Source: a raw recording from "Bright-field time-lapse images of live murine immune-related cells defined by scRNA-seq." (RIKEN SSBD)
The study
The depositors filmed single live mouse cells, isolated each with an automated cell picker and profiled it by single-cell RNA sequencing, which gave its type. One set covers three cell lines (T cell, leukemia, hematopoietic progenitor), the other primary blood CD4+ T, CD8+ T and B cells.

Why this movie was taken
It is one of many recordings made to pair live images with sequencing-defined cell types, and was not chosen for any event. This cell was typed as the hematopoietic progenitor line; the three lines were imaged as a mixture (inferred from the file name). No treatment, stimulus or control is recorded; medium, temperature and substrate are unknown. Greyscale transmitted light, 20x objective, one focal plane, no reporter: brightness is optical contrast and depends on focus. 30 frames, 1 min apart, 0 to 29 min, none dropped or averaged. The field is 32 x 32 µm, enlarged fourfold from 100 x 100 px (0.08 µm per pixel as shown; true sampling 0.32 µm), with fixed contrast. The crop appears re-centred on the cell each frame (inferred), so travel across the dish cannot be read.

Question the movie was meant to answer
What do the outline, size and internal texture of this cell look like over 29 min, and do they change?

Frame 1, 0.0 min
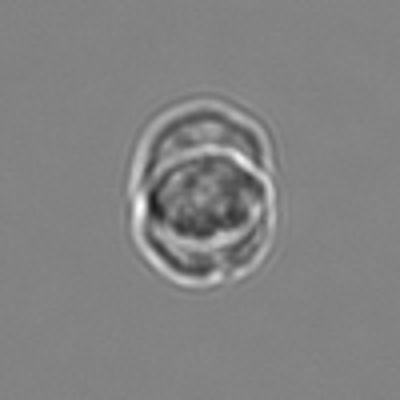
This is a single mouse hematopoietic progenitor-line cell. Cells of this kind usually grow loosely attached or suspended, with a large nucleus in a modest rim of cytoplasm. Beneath the plasma membrane, a contractile actin-myosin cortex resists internal pressure. Where the cortex weakens or detaches, membrane can balloon out as a bleb; where actin polymerizes, it can push out a protrusion. With no stimulus recorded, the movie probes unprompted behaviour: whether shape, size and interior hold steady over half an hour. Contrast comes only from refraction, so texture also depends on focus.

The cell is not a simple sphere at the start. It is oval, roughly 11 by 15 µm, and divided into zones. A dense, coarsely granular central body, about 7 by 9 µm, probably contains the nucleus, perhaps with crowded organelles. A paler, smoother cap lies at one end and a thinner crescent at the other. The cap meets the body at shoulders on both flanks, with a sharp arc between them, as a broad bleb beyond a persisting cortex would look. A cell overlapping in depth, or a swollen, injured cell with condensed contents, could look similar. The outer boundary is mostly smooth, apart from a small cleft at the crescent end. One frame cannot establish viability or distinguish active blebbing from a static, damaged form.

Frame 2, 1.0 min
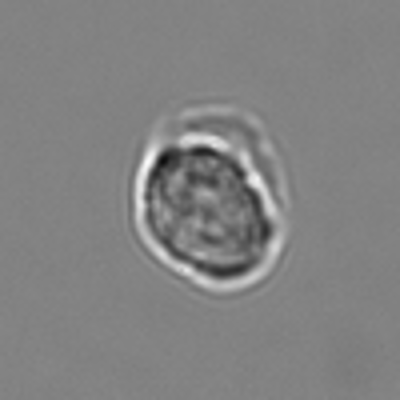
The cell has reshaped within a minute, which favours a mobile, probably living surface over the static, damaged form considered earlier. The granular body now fills about 10 by 12 µm and reaches the outer edge at the end opposite the cap, where the pale crescent and cleft have gone. The cap persists but is shallower, about 2 to 3 µm deep instead of 4, fainter, and skewed along one flank.

Probably the cortex is redistributing: contraction draws part of the cap back while cytoplasm and organelles flow into the former crescent. A nucleus could not plausibly enlarge this much in a minute, so the earlier compact body was probably cytoplasm gathered behind folds or a constriction, not a nuclear outline. The faint remainder could be a retracting bleb or a thin, veil-like protrusion. Tumbling of a loosely attached cell, or a focus shift, could also produce part of this change, so retraction is not yet established.

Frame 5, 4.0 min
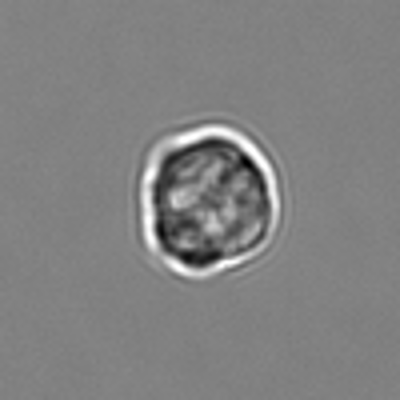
The cell has taken in its pale cap and is now a single compact body, consistent with an active cortex pulling a protrusion back. The loss took about two minutes: by 2 min only a faint, thin rim remained, now on the opposite flank, and by 3 min none was visible. The cell's long dimension fell from roughly 15 to 12 µm while the granular body stayed about 11 to 12 µm across, so the cap probably held little volume. That favours a thin, veil-like sheet over the broad bleb first proposed, though a bleb draining into the cell's unseen depth, or a cap rotated out of view, remains possible.

The surface did not relax into a sphere: at 4 min it has blunt corners and nearly flat sides that differ from those a minute earlier, suggesting uneven cortical tension. Coarser bright and dark patches inside probably reflect organelles shifting or the cell turning, though focus contributes. Nothing suggests swelling or lysis.

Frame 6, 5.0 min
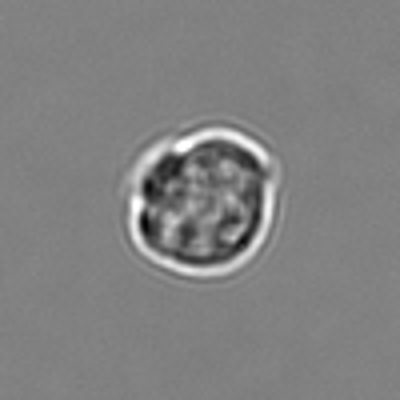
The cell is rounding up over most of its surface while starting to bulge in two restricted places, so its cortex is probably still remodelling locally. The blunt corner and shallow concavity of a minute ago have become a smooth arc, and the cell is now nearly equal in both dimensions, about 12 by 12 µm. There is no clear net change in size, so contents are probably being redistributed rather than gained.

On one flank, a stretch of surface roughly 5 to 6 µm long bows outward between two sharp shoulders, with a dimmer edge and dark material just inside. A much smaller, paler bump, 1 to 2 µm wide, interrupts the edge on the opposite flank. Abrupt shoulders suit early blebs, where membrane yields beside firmer cortex; low actin-driven protrusions or folds seen as the cell turns would look similar. The internal patches have rearranged throughout, so some rotation is plausible. The largely continuous outline gives no sign of rupture.

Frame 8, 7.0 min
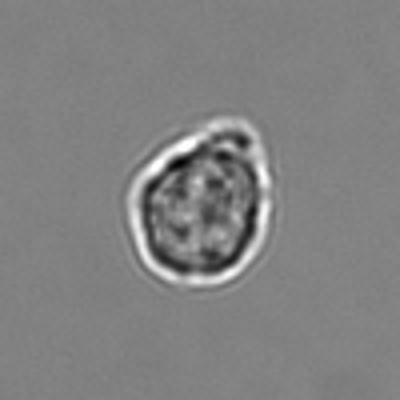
The cell is pushing out a more definite protrusion, and it turns as it does so. The two low bulges seen at 5 min are gone by 6 min. A blunt knob about 5 µm wide and 2 µm tall now stands on the previously smooth arc between them, flanked by a sharp cleft and a second low lobe. Either those bulges subsided as a new one formed, or the cell rolled.

By 7 min the cleft has smoothed out and the knob has become a tapered cap, stretching the cell to about 13 to 14 µm. The internal pattern has turned by about 20 to 25°, and the protrusion has shifted the same way by a similar amount, so this is probably one structure carried round by the body, not a site moving along the cortex. A dark arc separates the cap from a smoother, evenly rimmed body. Dark material inside the cap suggests that cytoplasm entered it, so this looks more like a bleb over a persisting cortex than the thin veil inferred for the first cap. Pressure from cortical contraction probably drives it, although an actin-rich protrusion or a fold seen obliquely could look similar. The recurrence supports repeated local remodelling, with no sign of rupture.

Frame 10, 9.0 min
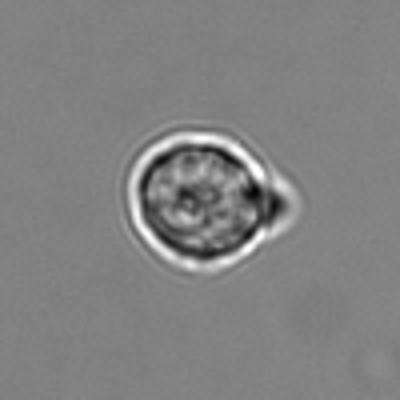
The cell widens its protrusion into a ragged lobe, then rounds the rest of its body while the lobe narrows to a cone. At 8 min the cap has become a pale, angular, granular lobe about 5 µm wide. It reaches 4 to 5 µm beyond a dark arc bounding the main body, but only about 2.5 µm beyond the rounded outline. About a quarter of the way round from it, the surface is pulled into a blunt corner with nearly straight flanks. By 9 min the corner is gone, the body is a smooth disc about 11 µm across, and the protrusion is a cone 2 to 3 µm tall with dark material at its neck.

The lobe's ragged, pointed edge fits an actin-supported ruffle better than the smooth, pressure-driven bleb I favoured at 7 min, though a bleb being retracted could also crumple. Contraction may have gathered its contents into the cone, but a flattened lobe turned edge-on would look the same. The protrusion shifts the same way around the body in both minutes. In the first, the internal pattern turns about 15 to 20° in that direction, so turning probably explains part of the roughly 40° shift and reshaping the rest. In the second, the texture is too scrambled to tell.

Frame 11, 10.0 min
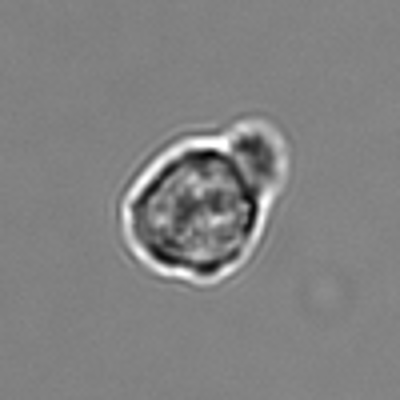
The cell again shows a broad lobe where a cone stood a minute ago, so the narrowing seen at 9 min was brief or only apparent. The lobe is about 5 to 6 µm wide and 4 µm tall, with a rounded rim and dark, mottled contents, and it is the tallest so far beyond the body's own curve. A dark, nearly straight edge still separates it from the main body. Cytoplasm probably refilled the cone or entered a fresh bleb beside it. The rounder outline makes a bleb more plausible again, although an actin-supported lobe could look similar.

The lobe sits about 45 to 50° back from the cone, reversing the drift of the previous three minutes and standing nearer the 8 min position. Steady turning or a site travelling one way round the cortex therefore cannot explain it; the cell may have rocked back, or the protrusion may have regrown. Some protrusion has stood on this side in every frame since 6 min, so a single lasting structure seen from changing angles is also possible.

The body has lost its smooth disc shape, gaining straight flanks, a blunt corner roughly opposite the lobe and a small bump nearby. Uneven cortical contraction could explain both this angularity and the lobe's filling. The outer boundary remains continuous.

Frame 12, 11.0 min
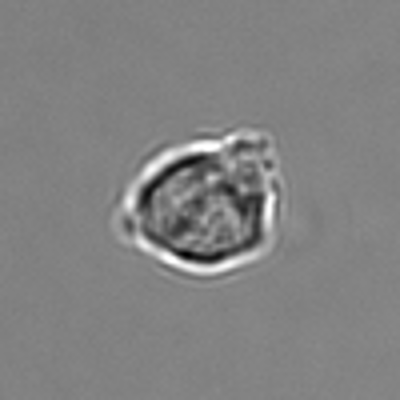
The cell is drawing its large lobe back toward the body while a small new bulge appears on nearly the opposite side. The lobe's rounded rim has become ragged and beaded, and it now stands only about 2 to 3 µm proud. The dark, nearly straight edge at its base has broken up into a stepped notch deeper inside the body, with granular material continuous across the junction. Actin and myosin reassembling under a bleb's membrane would crumple it this way as its contents return; a lobe tilting over the body, or a ruffling sheet, could look similar.

The lobe keeps almost the same bearing, so neither steady turning nor a steadily travelling active site explains this minute.

The new bulge, about 2 µm wide with a dark centre, sits at a former blunt corner, while the small bump seen a minute ago has flattened. Probably pressure found another weak spot in the cortex, though one frame cannot show whether the two events are linked. The body remains similar in size, with no sign of lysis.

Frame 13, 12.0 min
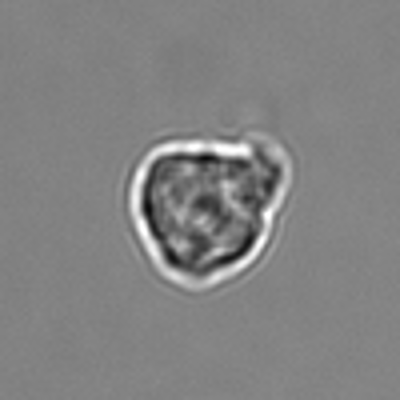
The cell has absorbed most of its lobe and lost the small opposite bulge, so its surface is settling at both sites together. The lobe now stands only about 1 to 2 µm proud, and its beaded margin has become a smoother rim between an abrupt shoulder and a shallow cleft. The stepped dark notch at its base is gone, and mottled cytoplasm runs continuously into the body. This supports retraction under a rebuilt cortex, although the smoother rim could instead mark a fresh, low bleb at the same site.

The opposite bulge was seen only at 11 min. Such a short life fits blebs in other cells, which expand for about 10 to 30 s and retract over 1 to 2 min (PMC4632591), but rotation could also hide it. The main lobe does not fit that cycle as one bleb: some protrusion has stood on this side in every frame since 6 min. It may be several blebs in succession, or one longer-lived protrusion such as the rear uropod that cultured human blood progenitors can form (PMC2794375).

The cortex still does not relax evenly: one flank has straightened and a blunt corner has sharpened, with a pale streak inside that may be a fold. At about 12 to 13 µm across, with an unbroken outline, the cell shows no clear swelling. Its internal patches have rearranged again, so some turning remains likely.

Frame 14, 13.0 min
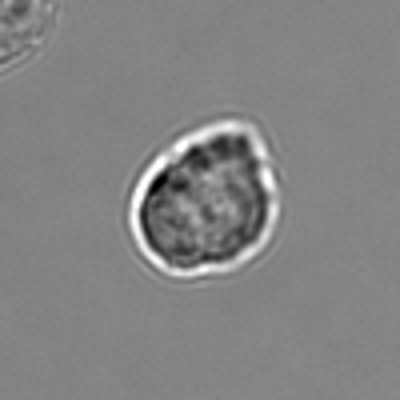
The cell has replaced its separate lobe with a single tapered end, becoming a teardrop about 13 to 14 µm long and 11 µm wide. The abrupt shoulder and shallow cleft have merged into nearly straight flanks, and the rim is now strong all the way to the tip. This fits a continuous cortex closing over the old bleb site and holding the surface under tension. The taper lies roughly 25 to 30° from the lobe's earlier bearing, so turning, or a new broad protrusion, could also contribute.

Opposite the taper, the sharp blunt corner has given way to a shallow dent, so tension has shifted there too. Inside, dark patches 1 to 2 µm wide line the taper and one flank, beside a paler, finely mottled region. They may be organelles or vesicles crowded around a large nucleus, or folds left by retraction.

A neighbouring cell has entered view without touching this one; either cell may have moved.

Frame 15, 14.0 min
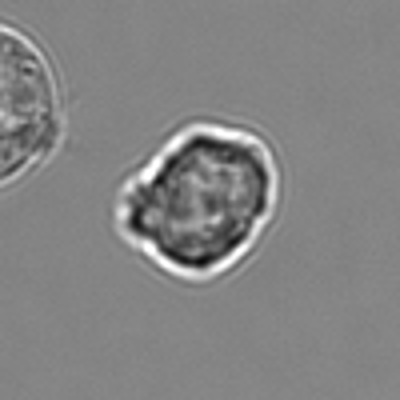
The cell has lost its tapered end and raised a new lobe on another flank, so the smooth, taut outline of 13 min lasted no more than about a minute. The lobe is about 5 µm wide and 2 µm tall, on a stretch of surface that was a smooth arc a minute ago. Its rim is broken and dimmer than elsewhere, and only a faint arc crosses its base. Cytoplasm, including a dark band around a pale spot that may be a vesicle, probably filled it through a locally weakened cortex. A crumpled rim could mean the bleb is already retracting, or that it is an actin-rich ruffle.

The taper has become a blunt corner and a rounded shoulder, and the opposite dent has become a corner, so tension has again shifted around the cortex. A turn of about 30° could align the old taper with the new corner, but it would not explain the lobe appearing.

The neighbour shows more of itself yet remains several micrometres away, so contact is not driving the lobe.

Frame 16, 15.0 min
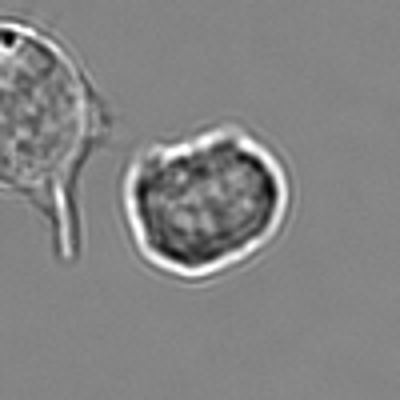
The cell turns by about 30° while flattening its 14 min lobe nearly in place. Its internal pattern and whole outline, corners included, rotate together by 25 to 35°, which makes this the clearest turn so far. Allowing for it, the lobe's old site has become the dim corner at one end of an uneven edge about 7 µm long. The pale spot still beneath that corner is therefore probably the same vesicle. The lobe has sunk to nearly the level of the body within about a minute, as a bleb drawn in under a rebuilt cortex would, though a flattening ruffle could look similar.

The flank beside it, nearly straight and intact at 14 min, has turned with the cell but has also changed, gaining a small step and a second dim corner. Cortex there is probably being rebuilt or folded, perhaps as the lobe's slack membrane spreads along it; low ruffles or early blebs remain possible. The overall size stays about 12 by 13 µm, so contents are probably being redistributed rather than gained.

The neighbour now shows a slender process about 6 µm long and a thin flank projection. Neither clearly touches this cell, so contact still does not explain its remodelling.

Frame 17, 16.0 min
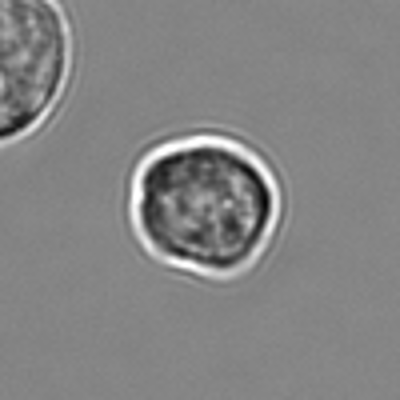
The cell has smoothed its disturbed flank and pulled itself into a rounder, more compact body, probably by rebuilding a continuous cortex under tension. The uneven edge with its step and dim corners is now an unbroken rim, and the outline has gone from about 13 by 12 µm to nearly 12 by 12 µm. This favours brief cortical repair or refolding at 15 min over lasting damage. A thicker rim and halo could mean that the cell stands taller, but a focus shift would add to this.

Tension is still uneven. Across the cell, the pointed corner has given way to a broad, low bulge beside a shallow dent, either reshaped in place or carried about 20 to 25° around by turning. The internal patches have rearranged too much to identify the earlier pale spot, so it cannot settle the question of rotation.

The neighbour now lies farther off and its slender process is no longer visible, having retracted, turned or left focus.

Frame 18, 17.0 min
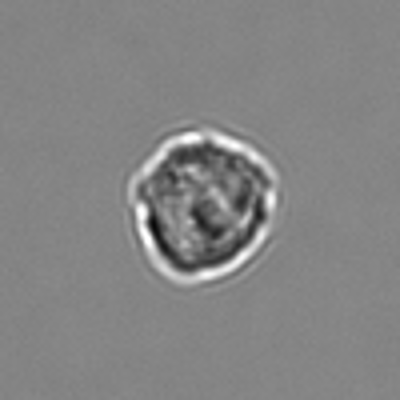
The cell has lost the taut, even outline of 16 min, and about half of its surface is now disturbed at once. Small steps on opposite flanks divide a smooth, strongly rimmed half from one with a dimmer, segmented edge, nearly flat facets and a tiny cleft. The cortex is probably loosening or being refolded across this broad sector, with membrane lifting slightly at the two shoulders. A broad, shallow bleb or low actin ruffles could look similar, and a tilt in focus could thin the rim on one side.

The cell still measures about 12 by 12 µm, so no large lobe has formed and nothing suggests swelling. The dent beside the low bulge has smoothed, leaving a blunt end about 30° away, through reshaping or turning. Inside, a dark curved band and a pale streak now lie near the centre; they may be folds or clustered organelles.

The neighbour has left view, so this activity continues without visible contact.

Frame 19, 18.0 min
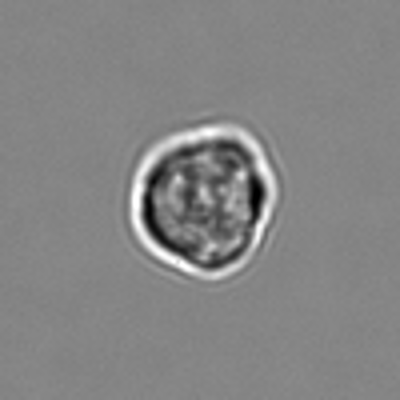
The cell has restored an even, continuous edge across the broad sector that was disturbed at 17 min, so that loosening or refolding was brief. The cortex has probably reassembled and tightened there: the step on one flank and the tiny cleft are gone, and the segmented facets now form an unbroken rim. That rim is thicker almost all round, so a taller cell or a focus shift may exaggerate the repair.

One site remains active. Where the opposite step stood, the surface makes a low bulge about 4 µm long, and a uniformly dark crescent about 1 µm deep separates it from the granular interior. Clear cytosol may be lifting membrane ahead of the organelles, as in an early bleb; a fold or dense edge material could look the same.

The blunt end lies about 20° farther round, beside a flattened flank, and the central dark band and pale streak have become scattered patches, so some turning is plausible. The cell remains near 12 by 12 µm.

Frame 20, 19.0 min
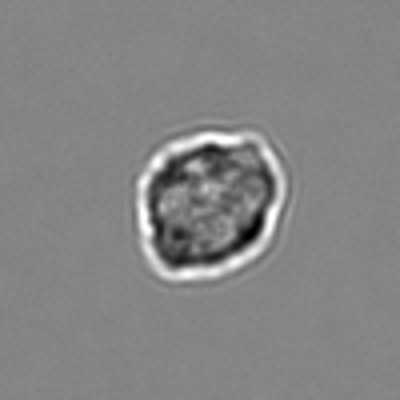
The cell has probably turned by about 35 to 40° while its cortex reshaped. The dark crescent and the blunt end both sit about that much farther round, in the same direction, and their spacing is nearly kept. That is better evidence for turning than the internal texture, although two sites could have shifted in parallel.

The crescent persists, but the edge above it is now nearly flat rather than bulging. This weakens my 18 min reading of clear cytosol lifting an early bleb; a fold or dense material at the edge now fits at least as well.

Turning does not account for the rest. A small rounded corner, 2 to 3 µm wide with paler contents, a dimmer rim and a shallow notch beside it, has formed where the surface was smooth, probably a new bleb or low ruffle. The opposite flank is finely scalloped, as if a tightening cortex were puckering slack membrane. The cell now measures roughly 13 to 14 by 11 to 12 µm, with its boundary unbroken.

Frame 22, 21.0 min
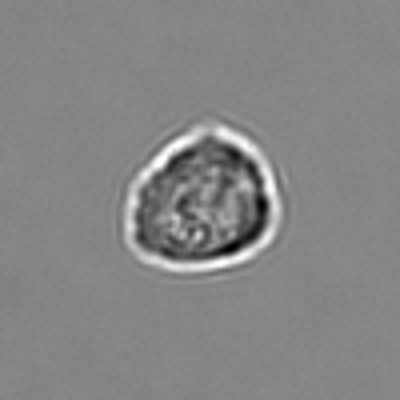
The cell has flattened its small corner lobe and gathered its cortex into a blunt peak, passing through a rounder stage. At 20 min the corner is gone, leaving a body about 12 µm across. Two dim breaks in its rim bracket an arc 4 to 5 µm long, while a sharp step indents the far flank. By 21 min one dim point remains, at the peak between straightened flanks, and the step is a shallow dent. Cortical contraction is probably pulling slack membrane toward a weak or folded site. A bleb or ruffle starting there, or a fold tilted into view, could look similar. Retained contents and an unchanged overall size argue against rupture.

The dark crescent thins at 20 min, then strengthens near its 19 min bearing, so it is a poorer landmark than I assumed and the case for a 35 to 40° turn weakens. The interior now looks finer and curled, from organelle movement, turning or focus.

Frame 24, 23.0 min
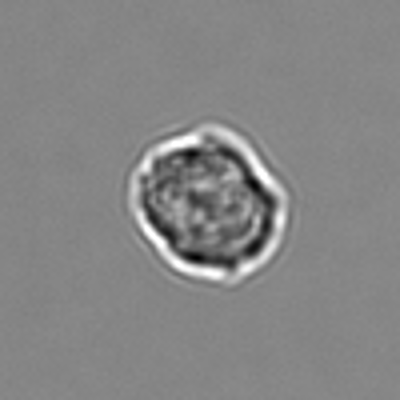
The cell first smooths its blunt peak into an oval, then becomes angular again with several active sites at once, so its cortex is still tightening and yielding locally. By 22 min the peak's dim point has closed, leaving a nearly continuous rim around a body roughly 13 by 11 µm, with a blunt taper and a shallow dent on one flank. This supports a brief fold or weak site at 21 min over rupture.

By 23 min abrupt steps and dim corners divide the rim into offset arcs between two nearly flat flanks. One broad sector bows outward, with a dark band and a pale inner arc just beneath it. Membrane may be lifting from a firmer layer, as in a low bleb, though folds or ruffles could look similar.

The long axis has shifted by about 65°, through turning or reshaping, but the new steps need local remodelling or folds rolled into view. Dark edge material, nearly all round at 22 min and patchy now, is no landmark for turning. Size shows no clear net change.

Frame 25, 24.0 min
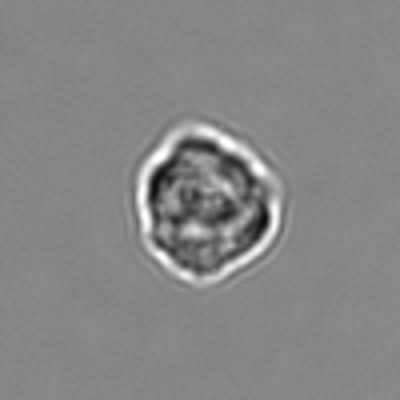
The cell has closed most of the steps in its rim and pulled its surface into an angular, roughly five-cornered outline, so cortical tension is again spreading along flanks and leaving slack or weak spots at the corners. The broad sector that bowed outward at 23 min is now a nearly straight flank running to a blunt taper, and the dark band beneath it has shrunk to a short patch. That fits a low bleb or fold being drawn in.

Two sites remain distinct. A blunt cap 3 to 4 µm wide, underlain by a dark arc, may be a fresh low bleb or ruffle; another corner has a dim rim with paler material beneath.

Simple turning in the plane explains this poorly: the dim corner barely moves, while the cap and the taper opposite it shift in opposite senses. Local reshaping or tumbling out of the plane fits better. The coarser, curved interior may be organelles packed around the nucleus, or focus. At about 13 by 12 µm, the cell shows no swelling or rupture.

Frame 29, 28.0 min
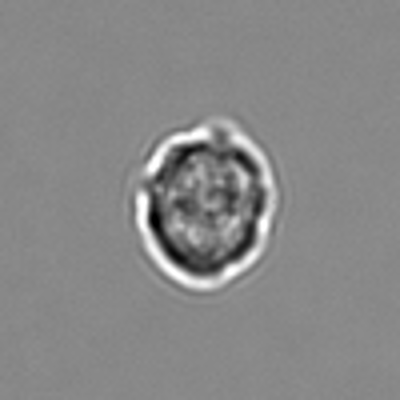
The cell rounds its corners into a smoother oval, then pinches, seals and bulges again within three minutes, so its cortex is still contracting unevenly. By 25 min the cap and dim corner have closed beneath a nearly continuous rim. At 26 min a sharp cleft indents one flank, with shallower notches opposite giving a lobed outline; cortical contraction probably drew membrane inward. By 27 min the cleft is a nearly flat flank with an oblique dark band inside, which argues against a division furrow, expected to persist and deepen. An abrupt rim step has meanwhile appeared across the cell.

At 28 min that step has become a shallow notch, while a new break lies near the former cleft. This may be one fold or weak site recurring, though turning could align different sites. A dim-rimmed bump about 2 µm wide has also emerged at one end, resembling the small, short-lived bulge at 11 min; a bleb is likely, a ruffle possible. At about 11 by 13–14 µm, the cell has elongated again without clear swelling or loss of contents.

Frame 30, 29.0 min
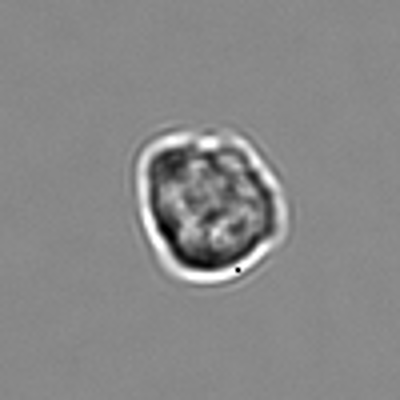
The cell has drawn in the small end bump and sealed its flank break within a minute, while a new low bulge rises on the opposite flank. The bump's life of about a minute suits a bleb retracted under a rebuilt cortex. A short, strong rim segment now lies slightly inward there between two dim gaps, perhaps membrane still being folded or pulled in. The new bulge, about 5 µm long and 1 µm proud, has a dim rim and ends at a blunt corner. It arose where the rim was already dim at 28 min, so pressure probably found a weak stretch, though a ruffle or turning remains possible. The one-pixel dark dot in the rim is probably signal overflow, not a pore.

The cell ends slightly elongated toward that corner, at about 13 by 11 to 12 µm. Its projected outline fell by about 15% in the first 4 min, as the pale cap went, and has stayed within several percent since. Over 29 min, its shape and texture changed almost every minute without growth in outline, division or lysis. The tallest lobes came in the first 10 min, with mostly lower bulges and folds later. That suggests a living, contractile cortex, but cannot separate blebs from actin ruffles.

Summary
This hematopoietic progenitor-line cell probably keeps its shape through a contractile actin-myosin cortex that resists internal pressure. Where that cortex weakens, membrane can bulge and cytoplasm follow, and rebuilt cortex can draw the bulge in. Actin polymerization could push out similar lobes, and the movie shows only the shape changes.

The cell began as a zoned oval, about 11 by 15 µm, and lost its pale cap by 3 min. From 6 to 12 min a protrusion stood on it in every frame: a knob, a ragged lobe (8 min, about 2.5 µm beyond the body's curve), a cone beside a smooth disc (9 min), then a broad lobe almost 4 µm tall (10 min), mostly absorbed by 12 min. The cell turned by about 20° a minute from 6 to 8 min, carrying the protrusion with it, and the protrusion swung back between 9 and 10 min. A teardrop at 13 min gave way to another lobe at 14 min, which flattened nearly in place by 15 min as the cell turned about 30°. From then on the cell alternated between rounder or smoother, more evenly rimmed forms (16, 18, 22, 25 min) and angular, stepped or notched ones (17, 20, 23, 26 min). It ended at about 13 by 11 to 12 µm with a new low bulge. No division or lysis appeared.

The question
The movie answers this partly. The outline clearly changes: the oval with a cap (0 min), the disc with a cone (9 min), the lobed form (14 min), the angular form (19 min) and the compact form with a low bulge (29 min) are all distinct. The projected outline shrank by about 15% in the first 4 min and then varied by only several percent. The main body stays about 11 to 13 µm across, while lobes stretch the long dimension to about 15 µm, but one focal plane cannot give volume. Texture changes from a zoned granular body to scattered patches and curved bands. In three intervals (6 to 7, 7 to 8 and 14 to 15 min) the pattern partly turned as a unit; in most others it could not be matched, so organelle movement, tumbling and focus cannot be separated. No nuclear boundary is secure. One cell cannot show what is typical of its type, and three other cells of this line, filmed the same way, differ: one stays nearly round, one carries a long lobe, and one has a persistent bud with changing tails and veils.

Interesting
1. The protrusion at 6 to 12 min outlasted a single bleb, which in other cells expands for 10 to 30 s and retracts over 1 to 2 min (PMC4632591). It may be repeated blebs at one site or one lasting structure, such as the uropod that cultured human blood progenitors form (PMC2794375). Confidence is low. Frames every few seconds with uropod markers (CD44, moesin) and an actin marker would decide.

2. Several bulges were seen in one frame only (11, 14, 28 min), and remodelling continued without visible contact. Spontaneous blebbing is moderately likely, especially at 14 to 15 min, where the lobe flattened nearly in place once turning is allowed for. Rolling and ruffles remain alternatives elsewhere. Image membrane and actin markers every few seconds in three dimensions: an early bleb should lack cortical actin, whereas a ruffle should contain it. Compare myosin II with Arp2/3 inhibition.

3. The rim's contrast roughly doubled in the first 4 min, without a clear change in its width, as the outline shrank and the cap went. The tallest lobes also came by 10 min. The cell may have drawn in a thin sheet and become taller, or focus may have shifted. Other cells of this line show no common early trend: one dims briefly while it shows a thin veil, and two keep tall protrusions to the end. A general settling after handling is therefore not supported. Confidence is low. Focus-stabilized z-stacks or quantitative phase imaging would measure height.

